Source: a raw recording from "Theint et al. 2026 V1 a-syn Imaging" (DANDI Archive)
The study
Lewy body dementias involve alpha-synuclein aggregates in cortical neurons and impaired visual perception. The authors inject primary visual cortex (V1) of Thy1-jRGECO1a mice with alpha-synuclein pre-formed fibrils, which seed aggregates, or a control solution, and image the awake mice through a cranial window over the following months.

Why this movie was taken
It is one of many recordings, made with gratings or a black screen, to measure visually evoked and spontaneous activity. Here awake, head-fixed mouse 271 views gratings 6 months after injection; the file does not say which injection it received. Two-photon imaging, upper layers of V1. Left: jRGECO1a fluorescence, brighter when neurons and their processes fire; it does not report aggregates. Right: same field, dF/F against each pixel's 30th percentile in this clip, black 0% to white +71%; faint flickering grain is photon noise. By protocol, gratings in one of 8 directions were shown to the opposite eye for 1 s, with 3 s of gray between; onset times and directions are not in the file. Excerpt of 59.6 s, 150 frames, each averaging 4 raw frames taken at 10 Hz (0.4 s per frame); aligned in plane, but motion in depth remains. Pixels are 1.1 µm.

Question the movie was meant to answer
Which neurons change their activity while gratings are shown, when, and by how much?

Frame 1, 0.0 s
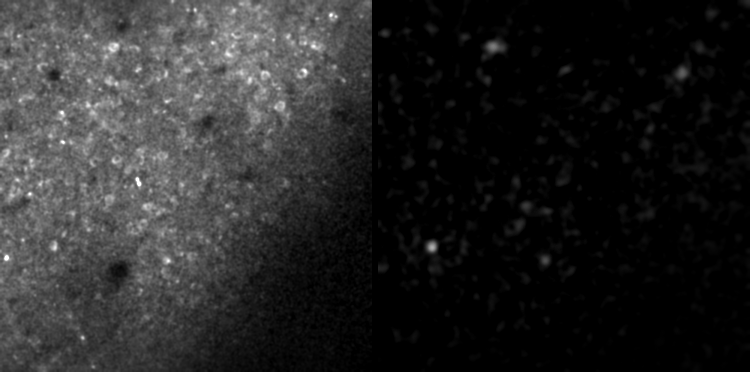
These are upper-layer neurons of V1 in an awake mouse, mostly excitatory pyramidal cells, since Thy1-jRGECO1a lines largely restrict expression to them (PMC6181368). jRGECO1a fills their cytoplasm but is kept out of the nucleus, so many somata appear as rings set in a hazy neuropil of dendrites and axons. Blood vessels, which lack the sensor, probably make the dark round gaps. The small, very bright spots show little dF/F now; they may be sensor trapped in lysosomes, known for jRGECO1a, and are not evidence of aggregates.

When a neuron spikes, voltage-gated channels admit calcium and the sensor brightens quickly. In V1 of Thy1-jRGECO1a mice the signal then halves in only 0.11–0.18 s (PMC6181368), so a cell that stays bright over several 0.4 s frames is probably still spiking. V1 neurons are typically orientation- or direction-tuned, so each grating should recruit a sparse, different subset, with gray periods letting them recover. Seeded alpha-synuclein could disturb this balance of excitation and inhibition, but this mouse's injection is unknown.

At this moment the network is mostly quiet. Only a few separated, soma-sized spots stand above their own baselines, the strongest toward the left side of the field, while most ring-shaped cells and the neuropil stay near zero. This could be spontaneous firing or the tail of an earlier response. The dim corner yields too little signal to call its cells silent.

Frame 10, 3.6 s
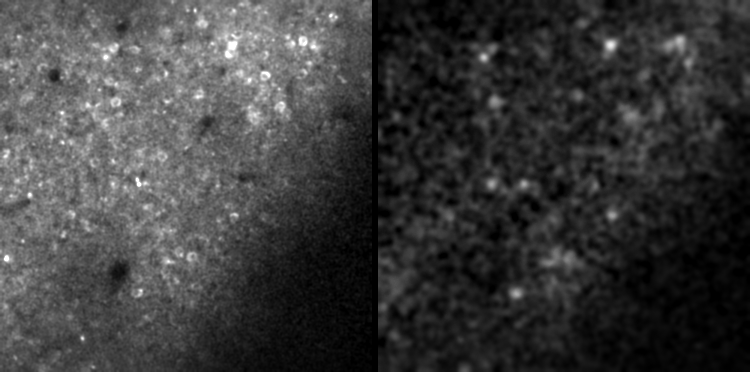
V1 neurons are now taking turns: small, scattered groups fire briefly against a mostly quiet network, and the active set keeps changing. The strongest burst so far came at 0.4 s, when an upper-left neuron reached the top of the dF/F scale (about +71% or more); it had more than halved by 0.8 s. The cell that led at 0.0 s, toward the left, is back at baseline, while a soma near the top of the field began brightening at 3.2 s and is stronger at 3.6 s, joined by roughly ten other scattered cells. In between, a different cell flared at 2.4 s and had faded by 3.2 s, as a short burst of spikes would.

The neuropil also rises at 3.6 s, as it did at 0.4–0.8 s, suggesting shared input reaching many dendrites and axons. A grating could do this, but the two rises are only about 3 s apart and gratings come every 4 s, so both cannot be onset responses; locomotion or arousal could drive one. The first largely vanished within 0.4 s, which this fast sensor allows: its half-decay in such mice is 0.11–0.18 s (PMC6181368).

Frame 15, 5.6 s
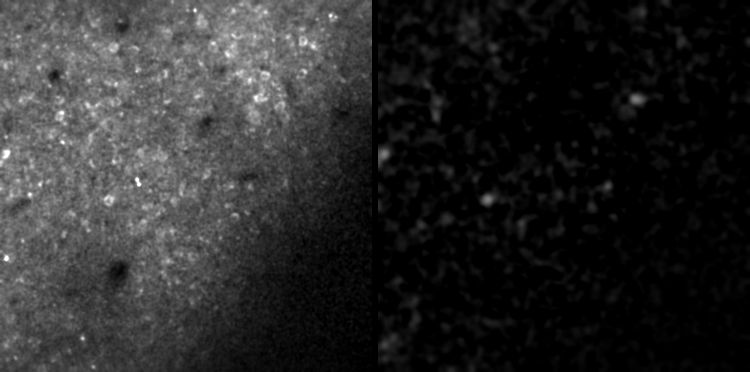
The broad activation crested and then collapsed, while individual neurons kept firing on their own schedules. At 4.0 s the neuropil and more than ten somata are up together; a cell beside the large lower vessel, already rising at 3.6 s, jumps to the top of the dF/F scale (about +71% or more) and has fallen to about half that by 4.4 s. The soma near the top of the field, also at the top of the scale at 4.0 s, stays active longer and fades by 5.2 s, probably because it kept firing.

A central neuron starts at 4.4 s, reaches the top of the scale at 4.8 s as most others decline, and is nearly back to baseline by 5.6 s, so recruitment is staggered. The neuropil stays raised from 3.6 to 5.2 s, about 2 s, which is longer than a 1 s grating plus the sensor's short decay would predict; input or recurrent firing probably outlasted any single brief drive. Its drop at 5.6 s leaves only a few weakly active cells while rings and steady bright spots look unchanged, so this is probably a real lull in activity.

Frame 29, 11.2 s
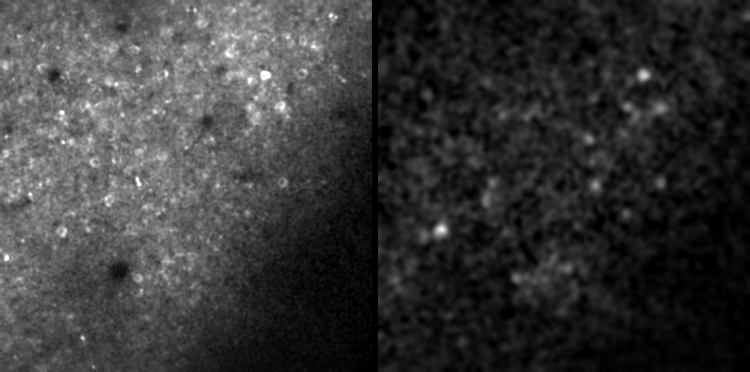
V1 neurons spend most of this interval firing sparsely, one small group replacing another, but the neuropil rises broadly twice, near 8.8 s and again at 10.8–11.2 s. One upper soma flashes strongly at 6.4 s and is gone by 7.2 s, when a neuron in the upper field reaches the top of the dF/F scale (about +71% or more) and some upper-right cells join; one of these still leads at 7.6 s. At 8.4 s roughly seven other cells are up.

At 8.8 s the neuropil is up and a lower-left neuron reaches the top of the scale. It falls to about a third of that by 9.2 s, then brightens again at 10.4 s, probably through a second burst. It is back at baseline by 11.2 s, when a different soma about 25 µm away fires strongly. So nearby cells need not fire together, as expected in mouse V1, where differently tuned neurons intermingle.

At 11.2 s about ten somata and the neuropil rise together, most densely in a patch beside the large lower vessel. This comes 7.6 s after the 3.6 s rise, close to two grating cycles, though the 8.8 s rise fits neither. Arousal could contribute.

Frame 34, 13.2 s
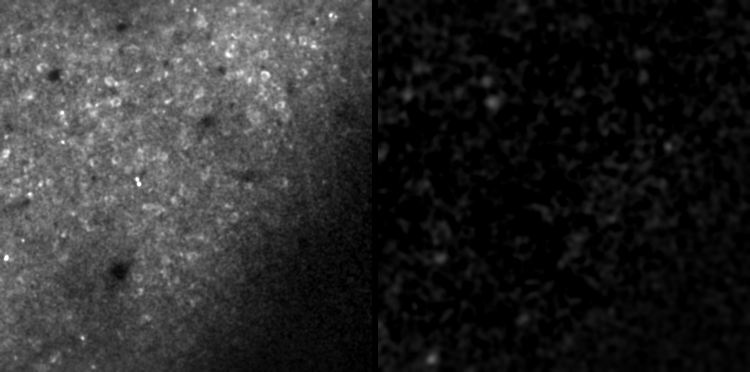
V1 neurons carry the broad activation through a relay of brief, staggered responses lasting about 1.5 s, and then the whole field falls quiet. The lower-left soma that led at 11.2 s has mostly faded by 11.6 s. Two right-of-center neurons about 50 µm apart, weakly active at first, peak together at 12.0 s, both at the top of the dF/F scale (about +71% or more), and decline by 12.4 s. They probably share input or tuning, though one coincidence cannot show this. A neuron beside the large lower vessel also crests at 12.0 s.

As the neuropil subsides, an upper-left neuron joins at 12.4 s and stays strong at 12.8 s. The upper-right soma, bright at 11.2 s, weakens and then brightens again at 12.8 s, suggesting a second burst.

By 13.2 s these strong cells and the neuropil are near or below baseline. A drop this large in 0.4 s fits the short half-decay of jRGECO1a in Thy1 mice (0.11–0.18 s, PMC6181368), and cell outlines stay as sharp as before, so firing probably did stop nearly together. The broad rise would suit a grating response, but arousal remains possible.

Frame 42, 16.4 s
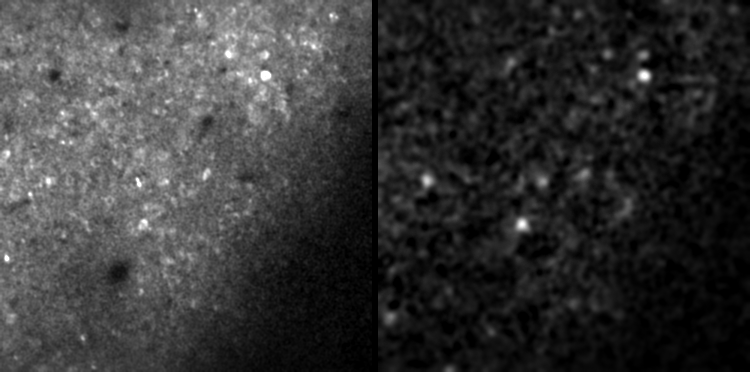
V1 neurons now produce their strongest responses one or two at a time, while shared activity comes and goes around them. The field stays quiet through 13.6 s. By 14.4 s the neuropil is up with several somata, led by a cell right of the large lower vessel that has all but faded by 14.8 s. A neuron toward the upper right then reaches the top of the dF/F scale (about +71% or more), stays strong through 15.6 s, probably by continued spiking, and is back near baseline by 16.0 s.

At 16.0 s two upper-right somata about 50 µm apart are intensely active although the neuropil has sunk again, so strong firing does not require broad activation. One fades by 16.4 s. The other, already weakly up at 15.2 s, persists, probably through longer spiking. At 16.4 s different cells above the vessel and at far left join as the neuropil rises modestly.

The broad rise that began near 14.0–14.4 s follows the one that began at 10.8 s by about 3.5 s, near one grating cycle. The display may also be readable directly: a faint, even extra light, clearest in the dim corner, has come on every 4 s, near 1, 5, 9 and 13 s, and the network went quiet just after most of these. It is probably stray light from the screen, though it does not show when the grating itself was on.

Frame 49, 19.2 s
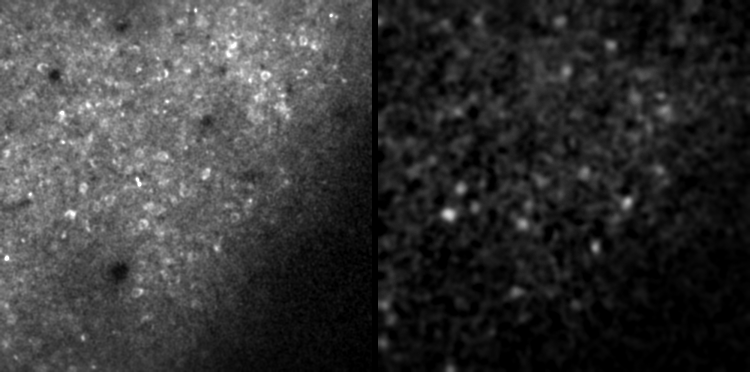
V1 neurons keep handing activity to new small groups, and the most sustained response occurs while the surrounding neuropil is quiet. The upper-right soma, strong at 16.4 s, is nearly back to baseline by 16.8 s, as a neuron right of and above the large lower vessel switches on. That neuron stays active through 17.2 s and strengthens at 17.6 s, when three other scattered cells join, so it probably fired repeatedly. By 18.4 s it is quiet and an upper-left soma dominates, which itself has faded by 18.8 s.

Almost the whole field drops at 18.8 s, then the neuropil and about ten somata rise together at 19.2 s, including the same right-of-vessel neuron, weaker this time. Shared visual input or arousal could drive this. However, ring-shaped somata look crisper from 18.4 s than at 16.4–17.6 s, suggesting the focal plane moved in depth, so some of the broad changes and weak cell signals may not be calcium.

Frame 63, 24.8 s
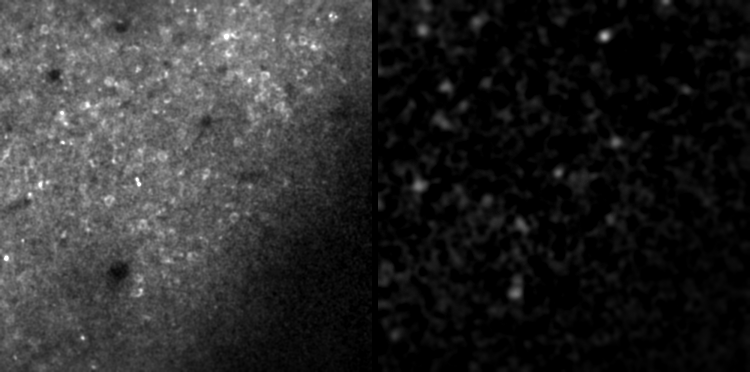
V1 neurons fall quiet and then fire again as a partly repeating group. By 20.0 s the brightest lower-left soma has faded and the neuropil has sunk, while a central neuron and another left of it strengthen. An upper soma leads at 20.4 s and a different central neuron reaches the top of the dF/F scale (about +71% or more) at 20.8 s. By 21.2–22.0 s most of these cells are near baseline and a few others, mostly in the upper field, lead.

At 22.8 s the first central neuron returns with several cells from the 19.2 s group, and the one that burst at 20.8 s reaches the top of the scale again at 23.6 s. At 24.0 s the central neuron and its left partner are up together again. Cell outlines elsewhere stay equally distinct while the group is absent, so the repetition is probably mostly real firing. The roughly 4 s repeat matches the grating cycle, but successive directions should favour different tuned subsets, so part of the group may follow any grating, or returning arousal.

At 24.4 s three more cells burst together: one near the top of the field, one above and one beside the large lower vessel. By 24.8 s they have declined, the one near the top still leading.

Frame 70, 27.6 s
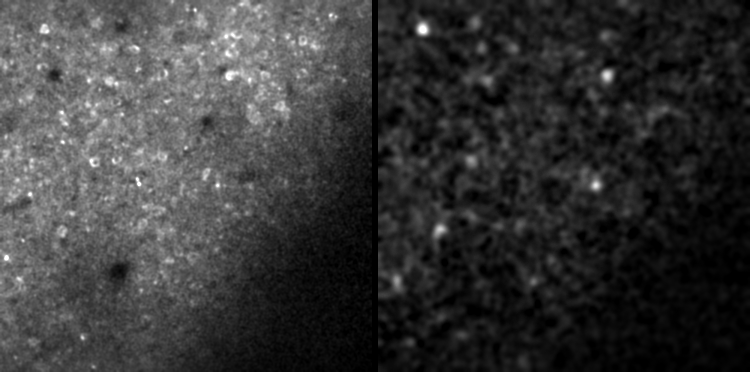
V1 neurons fall almost silent together and then fire again as a new group, with the neuropil rising around them. The soma near the top and the cell beside the large lower vessel have faded by 25.2 s, when a neuron left of center briefly leads; it is gone by 25.6 s. An upper-left soma then bursts at 26.0 s. At 26.4 s nearly all the tissue sits at or below baseline, yet that soma is still weakly up, as it is at 26.8 s, probably from a little continued spiking.

Recruitment then builds over 0.8 s. At 27.2 s a right-of-center neuron and an upper soma begin weakly, and both strengthen at 27.6 s as another upper-left neuron jumps to the strongest response and a lower-left cell joins. Shared input, perhaps a grating, could drive this: it comes 3.6 s after the 24.0 s activity, near one cycle. Arousal is an alternative. At 26.4 s the neuropil is about 11% below its usual level and the steady bright spots, which do not follow calcium, about 6% below theirs, so reduced light or a small focus shift may add to the silence but probably does not make it.

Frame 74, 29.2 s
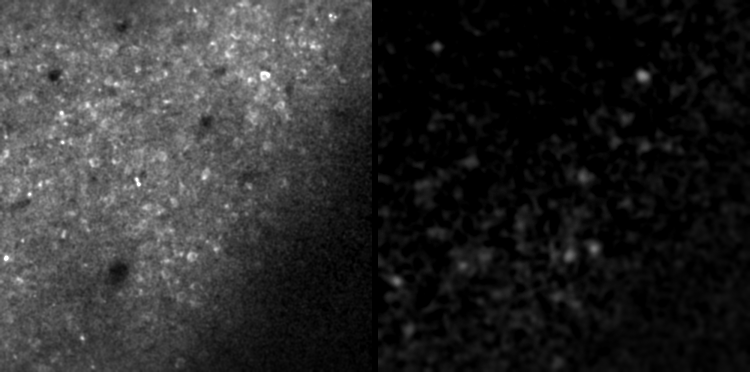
V1 neurons replace the 27.6 s group within 0.4 s, then build a more local, sustained response. By 28.0 s the upper-left, lower-left and two right-hand leaders have mostly faded, while two left-side neurons, an oval soma right of center and a soma above and right of the large lower vessel are up. That last neuron stays active through 28.4 s and peaks at 28.8 s, at the top of the dF/F scale (about +71% or more), suggesting repeated firing. Farther right of the vessel, several neurons join at 28.4 s, one of them briefly at the top of the scale, and remain up at 28.8 s, in roughly the region that was densely active at 11.2 s. Shared visual input could recruit them together, but a tilted focal plane could also bring neighbouring cells into view at once.

At 29.2 s most of the tissue sinks to baseline or below, though two of these cells remain weakly active and an upper-right soma newly brightens. The peak neuron falls to about a fifth of its peak in this 0.4 s, which is what a stop in spiking predicts for this sensor (half-decay 0.11–0.18 s in such mice, PMC6181368); a small focus shift may add to it.

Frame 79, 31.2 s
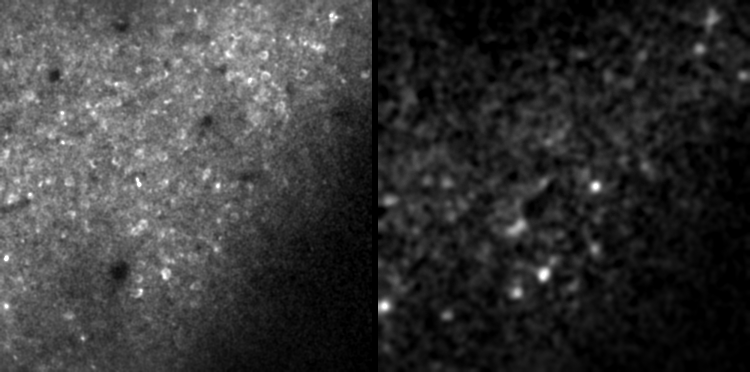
V1 neurons fire in a short burst, go quiet almost everywhere, then recruit a new group as the neuropil recovers. At 29.6 s an upper-left soma flares, joined by others including a cell right of the large lower vessel that was weakly active at 29.2 s; by 30.0 s nearly all have collapsed. At 30.4 s most tissue is below baseline, yet one upper neuron strengthens, probably by its own spiking. At 30.8 s the neuropil rises and a lower-left soma leads. By 31.2 s that cell is weaker, while two somata right of the vessel, one right of center and one at the far left brighten strongly.

Broad rises at about 3.6, 11.2, 19.2, 27.2–27.6 and 31.2 s lie near multiples of 4 s, so gratings probably drive some of them, though others, such as 29.6 s, do not fit. The collapse at 30.0 s is no faster than the sensor allows, and cell outlines stay distinct through it, so it is probably a real pause. At 31.2 s, however, a dark streak borders an elongated bright patch, suggesting displaced structure rather than calcium there.

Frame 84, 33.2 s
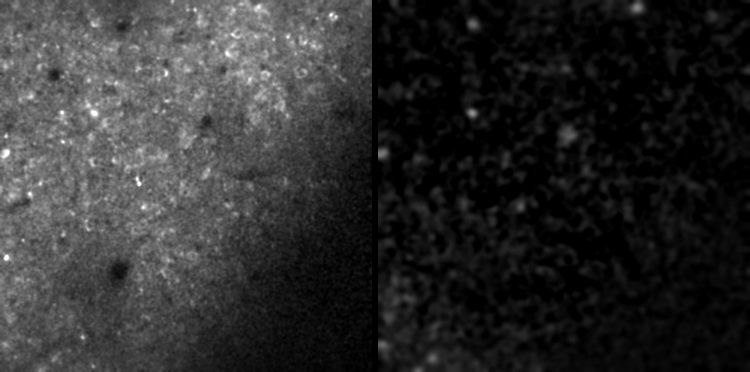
V1 neurons pass activity from the right-of-vessel group to upper-left cells, then nearly all fall quiet. Both somata beside the large lower vessel have mostly faded by 31.6 s. At 32.0 s an upper-left neuron flares; by 32.4 s it has weakened and its immediate neighbour, about 15 µm away, is moderately up. That neighbour reaches the top of the dF/F scale at 32.8 s (about +71% or more), probably from a burst of spikes. Two other cells, weaker at 32.0 s, peak at 32.4 s and have largely faded by 32.8 s, while a lower-left soma stays active throughout, so firing durations differ between cells.

The neuropil remains raised through 32.8 s and collapses at 33.2 s, when the bursting neuron is still weakly up. Several rings lose definition at the same time, so motion in depth probably deepens the silence.

The elongated patch at 31.2 s becomes a soma-sized spot at 31.6 s and is still faintly up at 32.4 s, so it may include a truly active cell, not only displaced structure.

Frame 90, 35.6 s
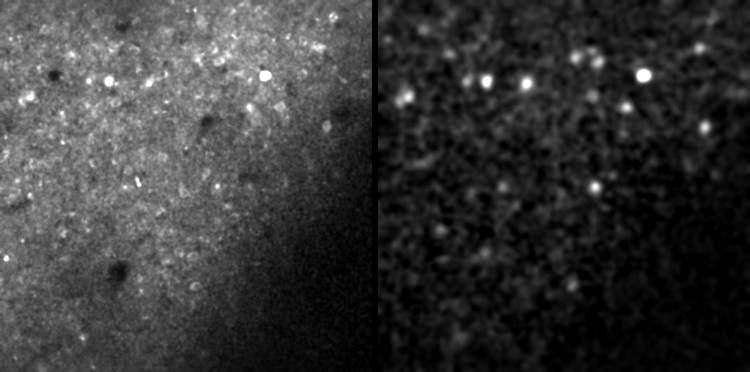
V1 neurons come out of a near-silent spell into one of the strongest group responses so far, concentrated in the upper field. At 33.6–34.0 s almost all tissue is below baseline, yet several upper-right rings stay well defined, so lost focus alone does not explain this silence.

At 34.4 s the neuropil and about a dozen somata rise within one frame, and an upper-right soma, an upper neuron and a cell right of center all reach the top of the dF/F scale (about +71% or more). The neuropil dips at 34.8 s and recovers. The upper-right soma fades by 35.2 s, but the right-of-center cell stays active through 35.6 s, suggesting repeated spiking. The upper neuron dips and recovers, while another about 45 µm to its left climbs steadily. At 35.6 s a further upper neuron reaches the top of the scale within 0.4 s. Its ring was already visible near baseline, so this is probably a true spike burst.

The group response begins at 34.4 s, 3.6 s after the previous rise began at 30.8 s, so grating drive would predict it, while its second crest at 35.2–35.6 s suggests activity that outlasts a single brief input. Arousal remains possible.

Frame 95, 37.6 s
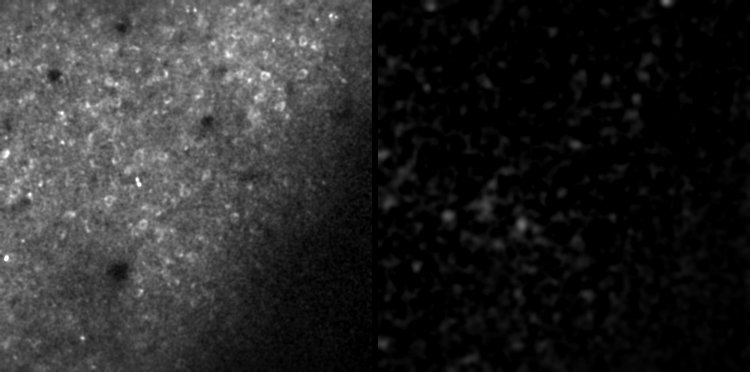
V1's strong upper-field response dies away cell by cell, then the network sinks into another near-silent spell. The neuron that reached the top of the scale at 35.6 s is still there at 36.0 s, falls to about 45% dF/F at 36.4 s, is weak at 36.8 s and near baseline by 37.2 s, while its ring stays well defined through 37.6 s. Calcium signals in such mice halve in 0.11–0.18 s (PMC6181368), so this graded fall in a cell still in focus suggests that spiking tapered off rather than stopped at once.

Others differ in timing. The upper neuron farther left stays strong through 36.8 s, probably by continued spiking, whereas its partner about 45 µm away drops by half at 36.0 s. A lower-left soma peaks at 36.0 s, and a cell beside the central vessel joins only at 36.8 s, so a single brief common input would not explain the whole sequence.

At 37.2 s these last two leaders are nearly gone, as expected for this sensor once firing stops. By 37.6 s most tissue is below baseline, despite crisp upper-right rings; two lower-left somata are weakly up.

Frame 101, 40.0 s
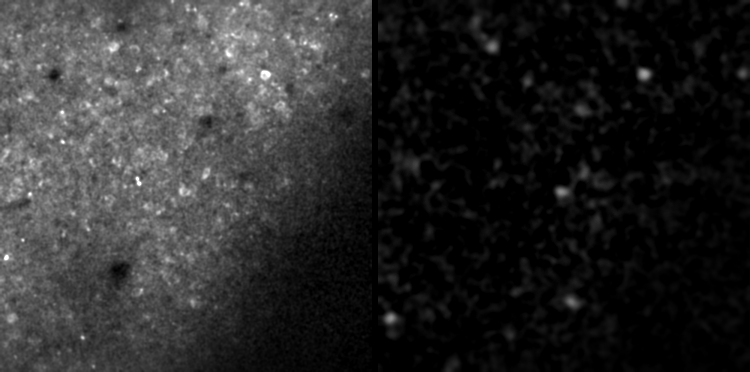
V1 neurons come out of the silence with a strong single-cell burst, and only then does the neuropil rise. An upper-left soma, weakly up at 38.0 s, reaches the top of the dF/F scale at 38.4 s, while much of the neuropil is still low. It then fades over about 1 s, several times slower than the sensor's own half-decay in such mice (0.11–0.18 s, PMC6181368), so it probably kept spiking at a falling rate, and it is modestly up again at 40.0 s.

At 39.2 s, as that cell declines, another about 40 µm away flares and weakens within 0.4 s. A neighbour to its right stays up through 39.6 s. The neuropil builds from 38.8 s, crests at 39.2 s and subsides by 40.0 s. That crest, 4 s after 35.2 s, strengthens the case for grating drive without proving it; the earlier burst may be spontaneous.

By 40.0 s a new scattered set leads. An upper-right neuron, its ring already in focus, is probably truly spiking, and a lower-left soma persists from 39.6 s. The central cells become distinct just as they brighten, so motion in depth may contribute there.

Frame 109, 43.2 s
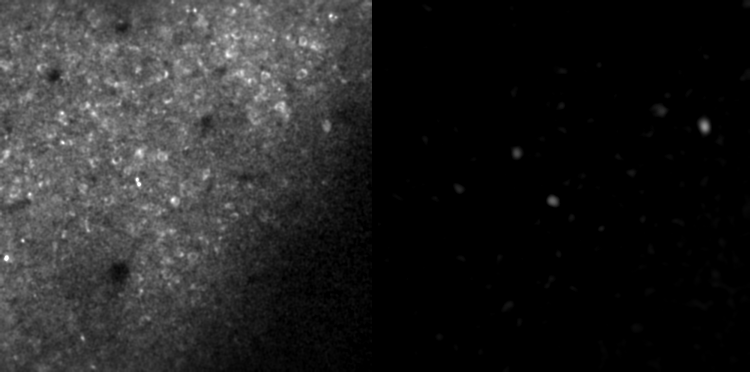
V1 neurons let the 40.0 s group decay, build a strong new group along the upper-right side at 42.4 s, and end with one strong burst in an otherwise silent field. The upper-right neuron, still up at 40.4 s, is weak by 41.2 s and then at baseline with its ring still visible, so it probably stopped spiking. A cell right of the large lower vessel is active only briefly at 40.4 s, and the neuropil rises for one frame at 40.8 s.

A left-of-center neuron brightens from 41.2 s to 41.6 s but has gone by 42.0 s as the neuropil climbs again. At 42.4 s the neuropil crests with about nine somata, most of them in the upper right and right of the central vessel, one at the top of the dF/F scale. This recruitment begins at 42.0 s, 3.6 s after activity returned at 38.4 s, so it fits a grating cycle roughly, although 43.2 s, one cycle after the 39.2 s crest, is nearly silent.

A neuron bordering the dim corner, already strong at 42.4 s, reaches the top of the scale at 42.8 s. It remains up at 43.2 s as the surrounding tissue falls below baseline, supporting a real burst, although its dim baseline can inflate dF/F.

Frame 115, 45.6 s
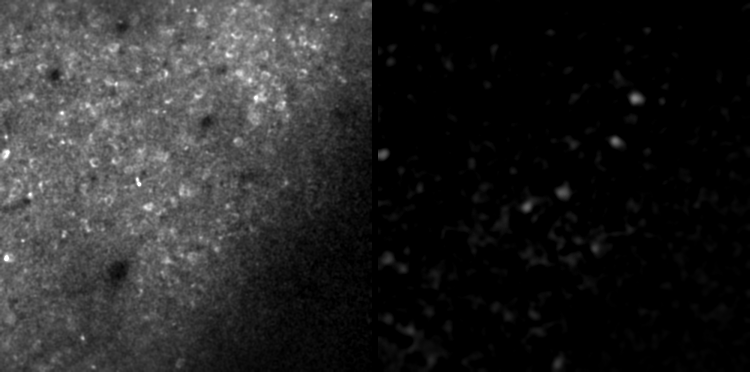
V1 neurons come out of the silence with a closely timed pair of upper-right bursts, and a new scattered set follows. The neuron bordering the dim corner is back at baseline by 43.6 s, as the upper-field neuropil rises and a left-side soma fires briefly. At 44.0 s one upper-right neuron reaches the top of the dF/F scale (about +71% or more) while another, about 40 µm away, is strongly up. Both rings were visible beforehand, so these are probably real spike bursts. The first drops sharply by 44.4 s but the second stays up, so they may share input yet fire for different durations.

At 45.2 s nearly the whole field brightens, even the dim corner, and falls back within 0.4 s. The corner's part is probably screen light, since a similar small, even increment recurs every 4 s. It is several times too small to explain the brightening of the tissue, and the steady bright spots change by only about 3%, so most of that is probably a brief neuropil calcium rise, with few somata joining. By 45.6 s several separate somata lead, including an upper-right one near the earlier pair.

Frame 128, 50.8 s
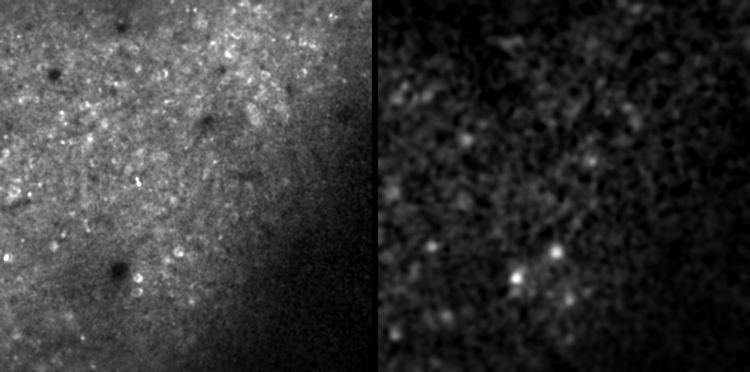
V1 neurons fire one or two strong bursts at a time, sink into perhaps the deepest silence so far, then recruit a new group beside the large lower vessel. At 46.4 s a neuron bordering the dim tissue dominates; it is still strong at 46.8 s, when a left-side soma also bursts for a single frame, and both are near baseline by 47.2 s. A far upper-right cell, already up at 46.4 s, stays up and peaks at 47.6 s, probably through continued spiking. The neuropil rises at 46.8 s and again at 47.6–48.0 s, when few somata are more than weakly active, then subsides.

At 50.0 s virtually all the tissue is at or below baseline. The neuropil is about 13% below its usual level, but cell outlines are as distinct as usual and the steady bright spots dim by only about 4%, so this is probably mostly a real loss of calcium activity.

By 50.8 s two somata about 50 µm apart are intensely active and the neuropil is raised. Their rings also become distinct only now, as spiking brightens them, though slight refocusing may add. The 48.0 s and 50.8 s rises are under 4 s apart, so at most one is a grating-onset response.

